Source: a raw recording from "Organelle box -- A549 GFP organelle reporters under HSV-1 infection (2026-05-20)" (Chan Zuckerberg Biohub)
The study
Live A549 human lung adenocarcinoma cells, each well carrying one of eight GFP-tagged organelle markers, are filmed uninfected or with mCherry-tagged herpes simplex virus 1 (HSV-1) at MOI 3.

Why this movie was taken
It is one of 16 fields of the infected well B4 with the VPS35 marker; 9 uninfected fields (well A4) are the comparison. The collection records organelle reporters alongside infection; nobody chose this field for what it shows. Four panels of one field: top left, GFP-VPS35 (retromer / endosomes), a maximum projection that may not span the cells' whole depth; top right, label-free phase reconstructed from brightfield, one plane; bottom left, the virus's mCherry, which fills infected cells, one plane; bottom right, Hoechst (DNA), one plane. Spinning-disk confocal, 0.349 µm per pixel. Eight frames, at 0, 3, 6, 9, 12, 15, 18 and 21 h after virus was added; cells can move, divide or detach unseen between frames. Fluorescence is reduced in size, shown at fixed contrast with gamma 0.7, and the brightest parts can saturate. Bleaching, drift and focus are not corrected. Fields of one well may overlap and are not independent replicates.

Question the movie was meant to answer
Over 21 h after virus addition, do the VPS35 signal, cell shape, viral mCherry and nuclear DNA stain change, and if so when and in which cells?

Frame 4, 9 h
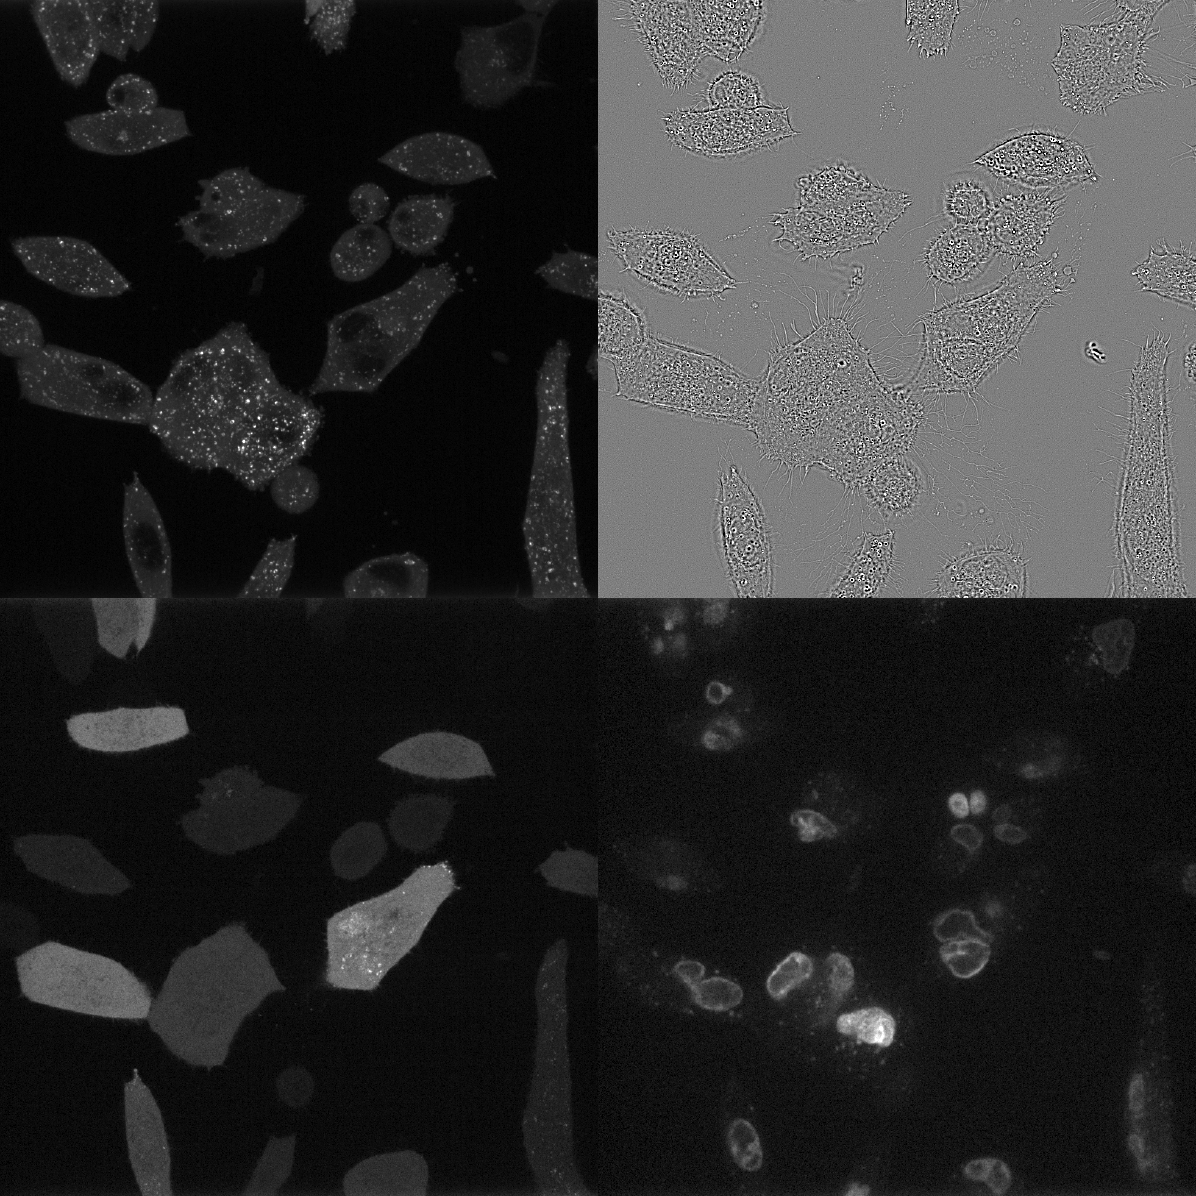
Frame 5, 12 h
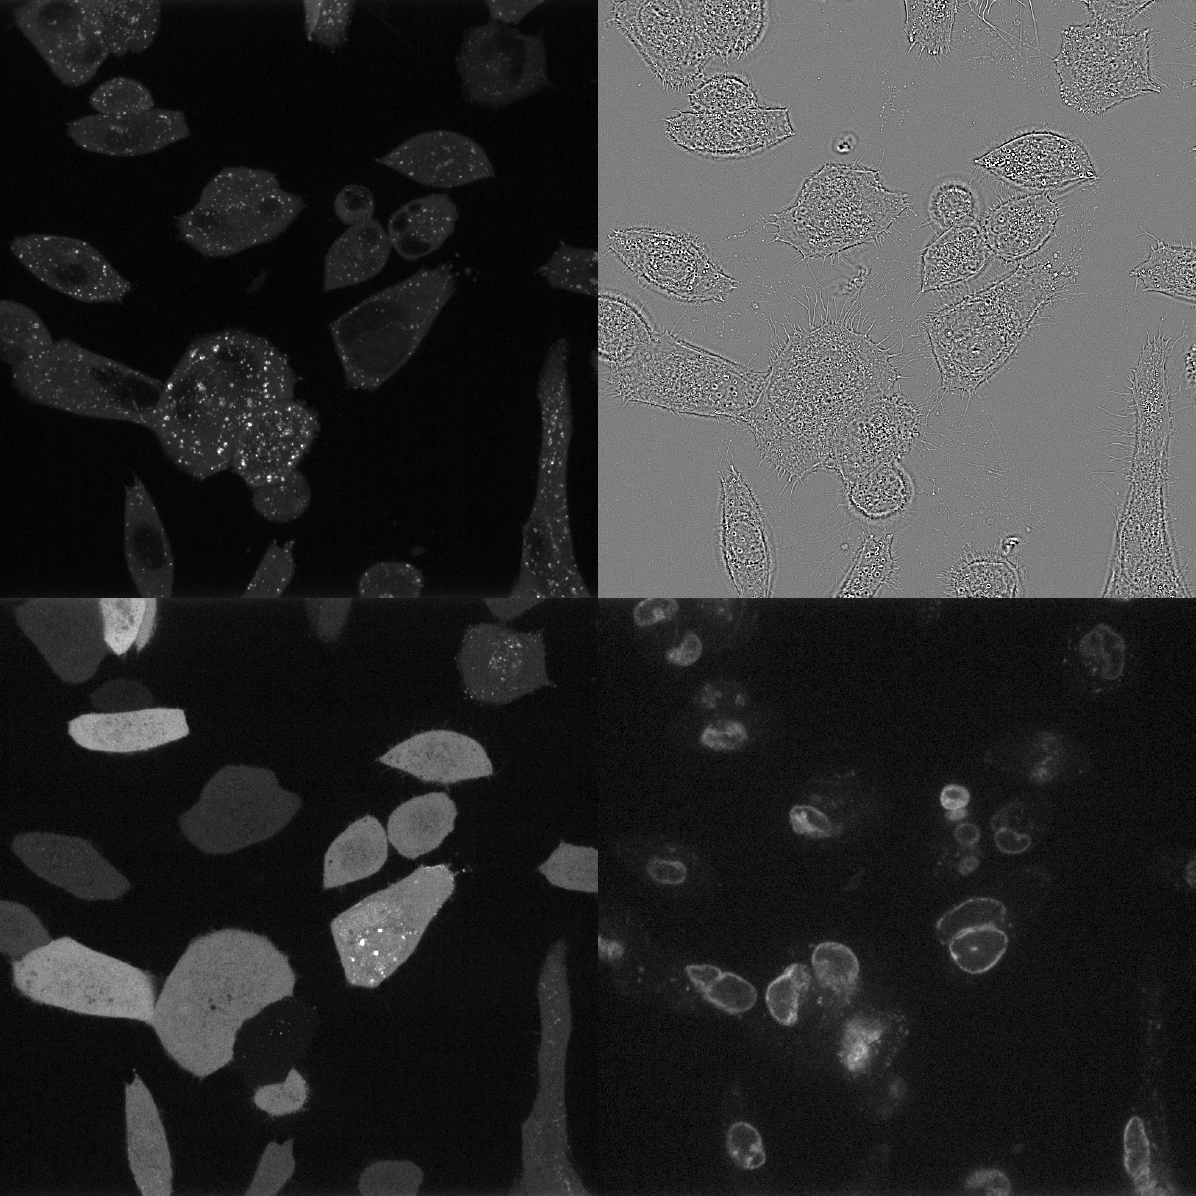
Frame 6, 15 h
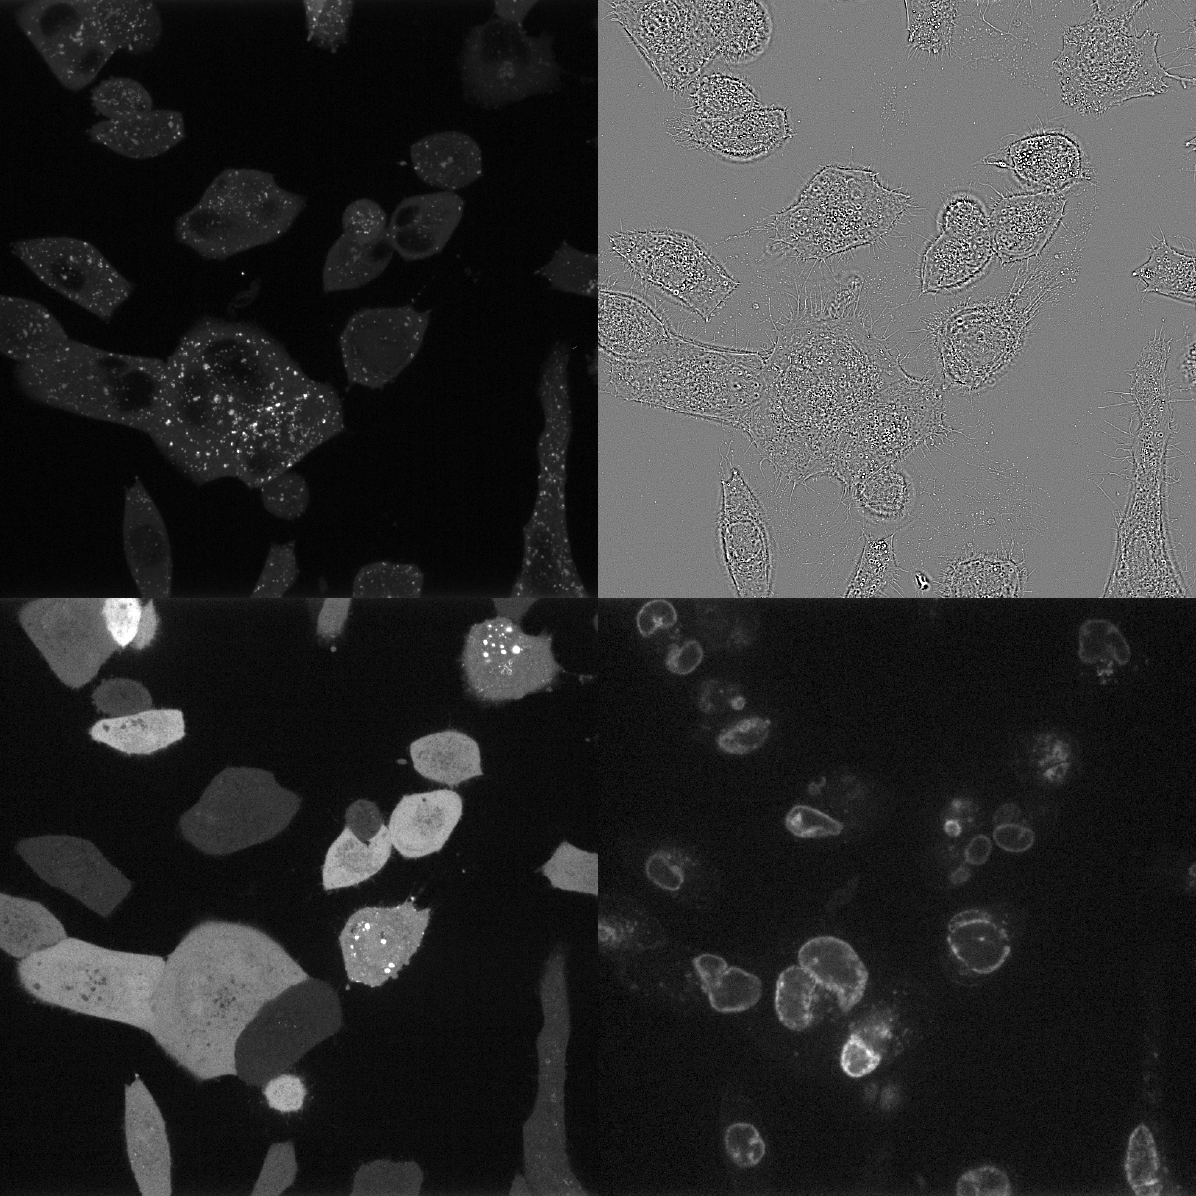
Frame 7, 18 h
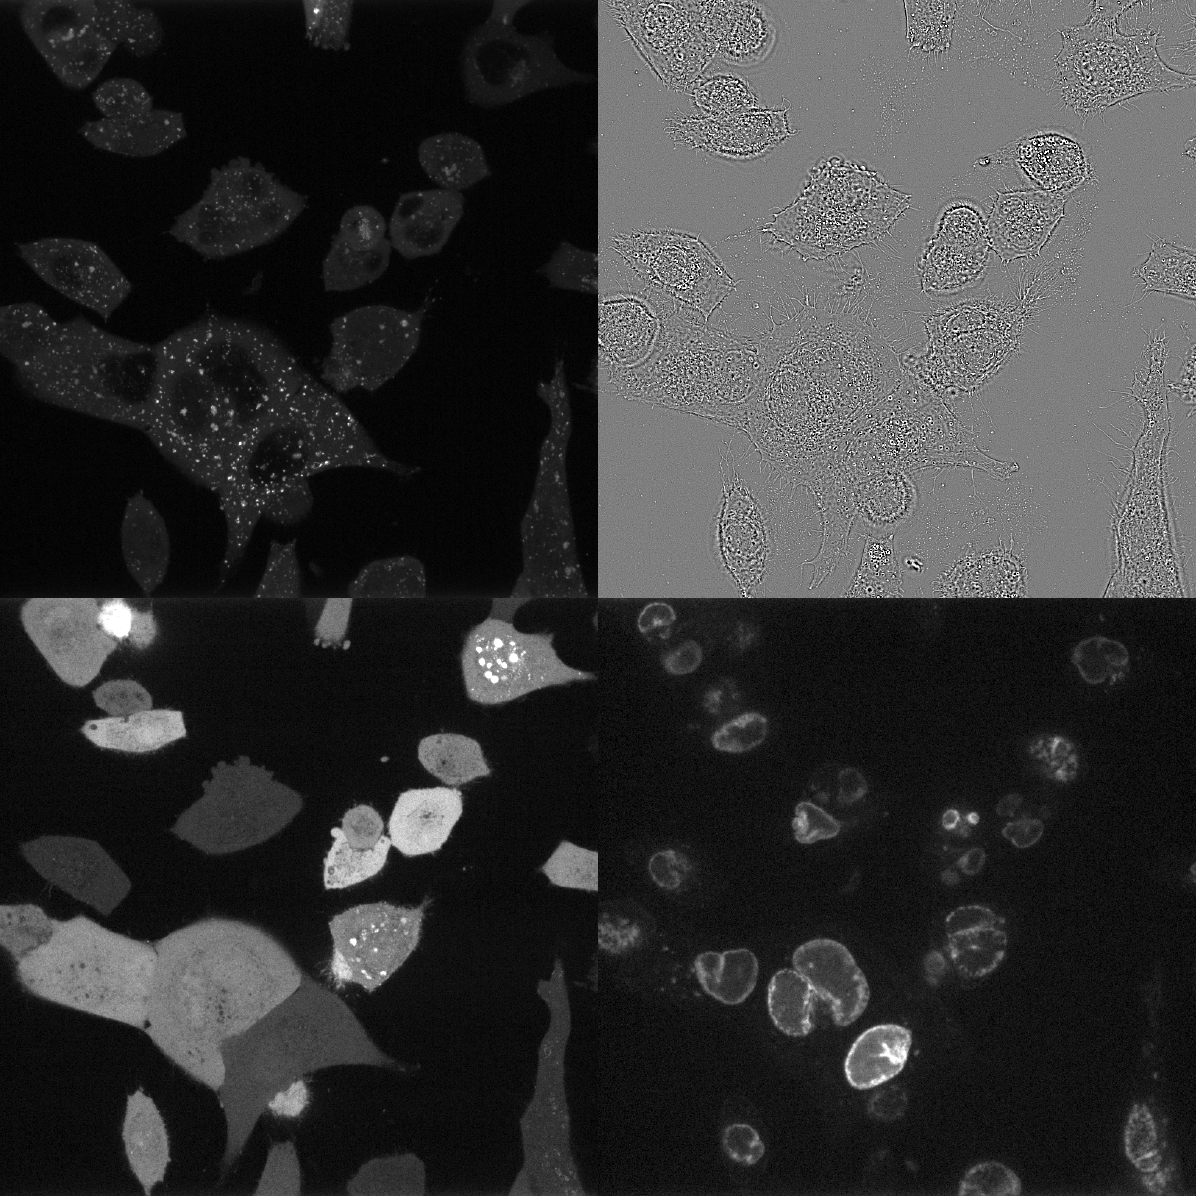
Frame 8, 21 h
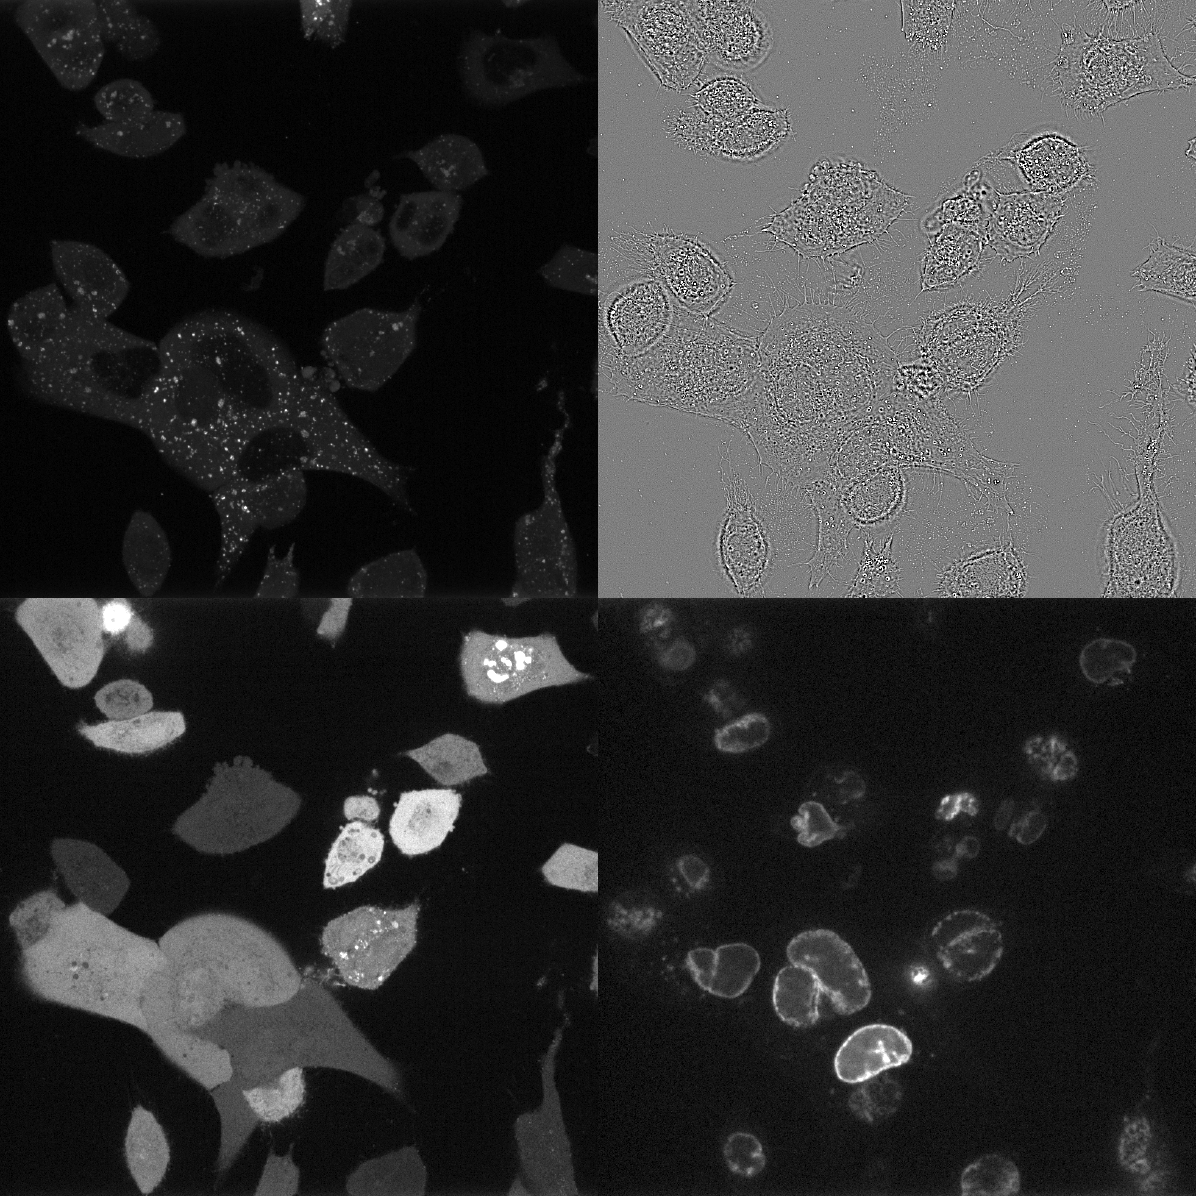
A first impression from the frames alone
Advanced DNA margination in cells with little viral reporter. Seen: the neighbour is nearly mCherry-negative at 12 h and weak at 15 h, yet by 15 h its nucleus has a bright DNA rim and internal clump and becomes a large oval by 18 h. The notes also record a DNA rim in the low-mCherry central-upper cell at 12 h. Known: HSV-1 replication compartments can displace host chromatin. Inference: viral DNA replication may outrun the reporter, because of promoter timing, host shutoff, reporter loss or defective genomes; alternatively, a non-viral stress alters chromatin. The reporter may therefore misstage cells.

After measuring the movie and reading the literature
Dim viral reporter, yet host DNA is marginated
In one well of HSV-1-infected cells, some cells with only a dim red viral reporter already have host DNA pushed to the edge of the nucleus, but none of the rimmed nuclei was red-negative by the control range, and whether the DNA change or the reporter comes first could not be settled with 3-hour frames.

Untested first: the movies have no viral DNA or ICP8 stain, Hoechst z-stack or inhibitor, and the record does not name the reporter's promoter. Whether viral replication outruns the reporter therefore cannot be decided here.

HSV-1 replicates in the nucleus, and its growing compartments push host chromatin to the envelope. The first reader saw this in two cells with little mCherry. Both were over-read. The neighbour of the bright-VPS35 cell is dim, not negative, at 12 h (about 17 units above background; haze beside bright cells 2-4) and reaches about +170 at 21 h. Its nucleus is blurred at 12 h; a rim is visible at 15 h but scores above the uninfected maximum of 1.43 only at 18-21 h (1.89, 1.99). The central-upper cell has been red since 6 h and plateaus low; its crescent is clear by eye but scores at most 1.44.

Margination is common across the four infected fields: median rim score rises from 0.98 at 0 h to 1.63 at 21 h, while 0 of 317 uninfected nucleus-frames exceed 1.43. At 15-21 h, 7 of 13 in-focus dim nuclei (red 15-80) are rimmed, against 54 of 65 above 300. Against brightness-independence, dropping the focus filter gives a steady rise with red, from 1 of 4 to 55 of 80. Bright reporter therefore does carry stage information; dim reporter does not rule margination out.

Order is unsettled. With a strict rim threshold and red >5, red came first in 18 of 29 watched transitions, in the same frame in 10, second in 1. With a more sensitive rim threshold, rim came first in 3 of 24 or 4 of 23; if red must exceed 40, in 6 of 29. At the control-maximum red threshold rim was never first. Inspection shows some nuclei scored unrimmed already have rims, so red-first is overcounted. Eighteen tracks were rimmed from their first scored frame. Sampling every 3 h hides shorter lags.

The best reading is ordinary infection with variable reporter onset and amplitude. The caution that dim mCherry can understage a cell is supported for a minority; replication outrunning the reporter is not shown. Most dim rimmed examples (18 of 24 nucleus-frames) come from one field, and all from one well.

The nearest opened paper, PMC6832731, shows margination with compartment growth in live Hoechst-stained cells; PMC6570482 and PMC10901367 show single-cell variation in HSV-1 expression. What remains is a small per-cell comparison of rim and reporter.

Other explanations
1. Nuclear remodelling precedes useful reporter signal in a minority (about 15%). For: rim first in 1 of 29, rising to 3 of 24 or 4 of 23 with a more sensitive rim threshold and to 6 of 29 if red must exceed 40; one B_4_10 nucleus has rim 1.62 at red 3.2, reaching 112 three hours later. Against: 0 of 23-29 at the control-maximum red threshold; that nucleus falls back to 1.32 at 12 h; its red of 3.2 is within haze range (2-4). Lags under 3 h are invisible.

2. Focus/section artefact (under 5% for the phenomenon; likely for details). Hoechst is one plane; the neighbour is blurred at 9-12 h and changes section. Requiring sharp edges also favours rimmed nuclei, so filtered fractions are biased upward. Against: 0 of 317 uninfected nuclei exceed 1.43 in the same optics; neighbour rim sharp at 18-21 h.

3. Non-viral stress or bystander effect (about 3%). Against: both cells are mCherry-positive and uninfected wells lack the rim; without a viral stain it is not excluded for single cells.

4. Defective genomes, shutoff or reporter loss in the central cell (20-30% for that cell alone). Plateau seen, cause untested.

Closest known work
Nearest: PMC6832731 (passages opened): live Hoechst and EYFP-ICP4 HSV-1 in Vero cells; chromatin moves to the periphery as replication compartments expand, 2-9 h. Same rim; it has the compartment marker this dataset lacks. Left as new: only a per-cell comparison of rim score with a cytoplasm-filling reporter, in one A549 well.

PMC5378911 and PMC5473834 (abstracts only): marginated chromatin in late HSV-1 infection.

PMC6570482 (passages opened): extreme cell-to-cell variation in timing and level of viral expression; later onset peaks at 8 and 11 h attributed to secondary infection. No Hoechst-rim measure in the passages read.

PMC10901367 (passages opened): dual-reporter HSV-1; early-reporter onset only weakly predicts late-reporter onset (R2 0.23, neurons). No chromatin measure in the passages read.

PMC5138200 (passages opened): mCherry accumulates more slowly under TSA, which also lowers the number of genomes expressed; a candidate cause of dim cells.

PMC12153267 (passages opened): heterogeneous late-protein reporter, with a threshold for progeny.

PMC6249643 (passages opened): HSV-1-GFP cytopathic effect by holotomography; different measurement.

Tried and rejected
Rim without reporter: 0 of 27 in-focus nuclei at control-range red from 6 h; few late negatives. 'Reporter precedes rim in 28 of 29': withdrawn as a strong claim, since it depends on a strict rim cut-off and lenient red cut-off and visibly rimmed nuclei were scored unrimmed. 'Rim hardly follows brightness': narrowed, since the focus filter enriches rims and the unfiltered data show a rise with red. A 100-fold range of red at rim onset: withdrawn. Neighbour's rim at 12 h and nuclear growth at 15-18 h: not accepted (focus, section).

Artefacts: the GFP projection is not used for the measurements. Single-plane Hoechst can create or hide a rim in one nucleus, 3 h sampling can make events look simultaneous, and gamma inversion and 8-bit clipping limit faint and bright levels. None explains the infected-versus-uninfected difference in the fields opened.

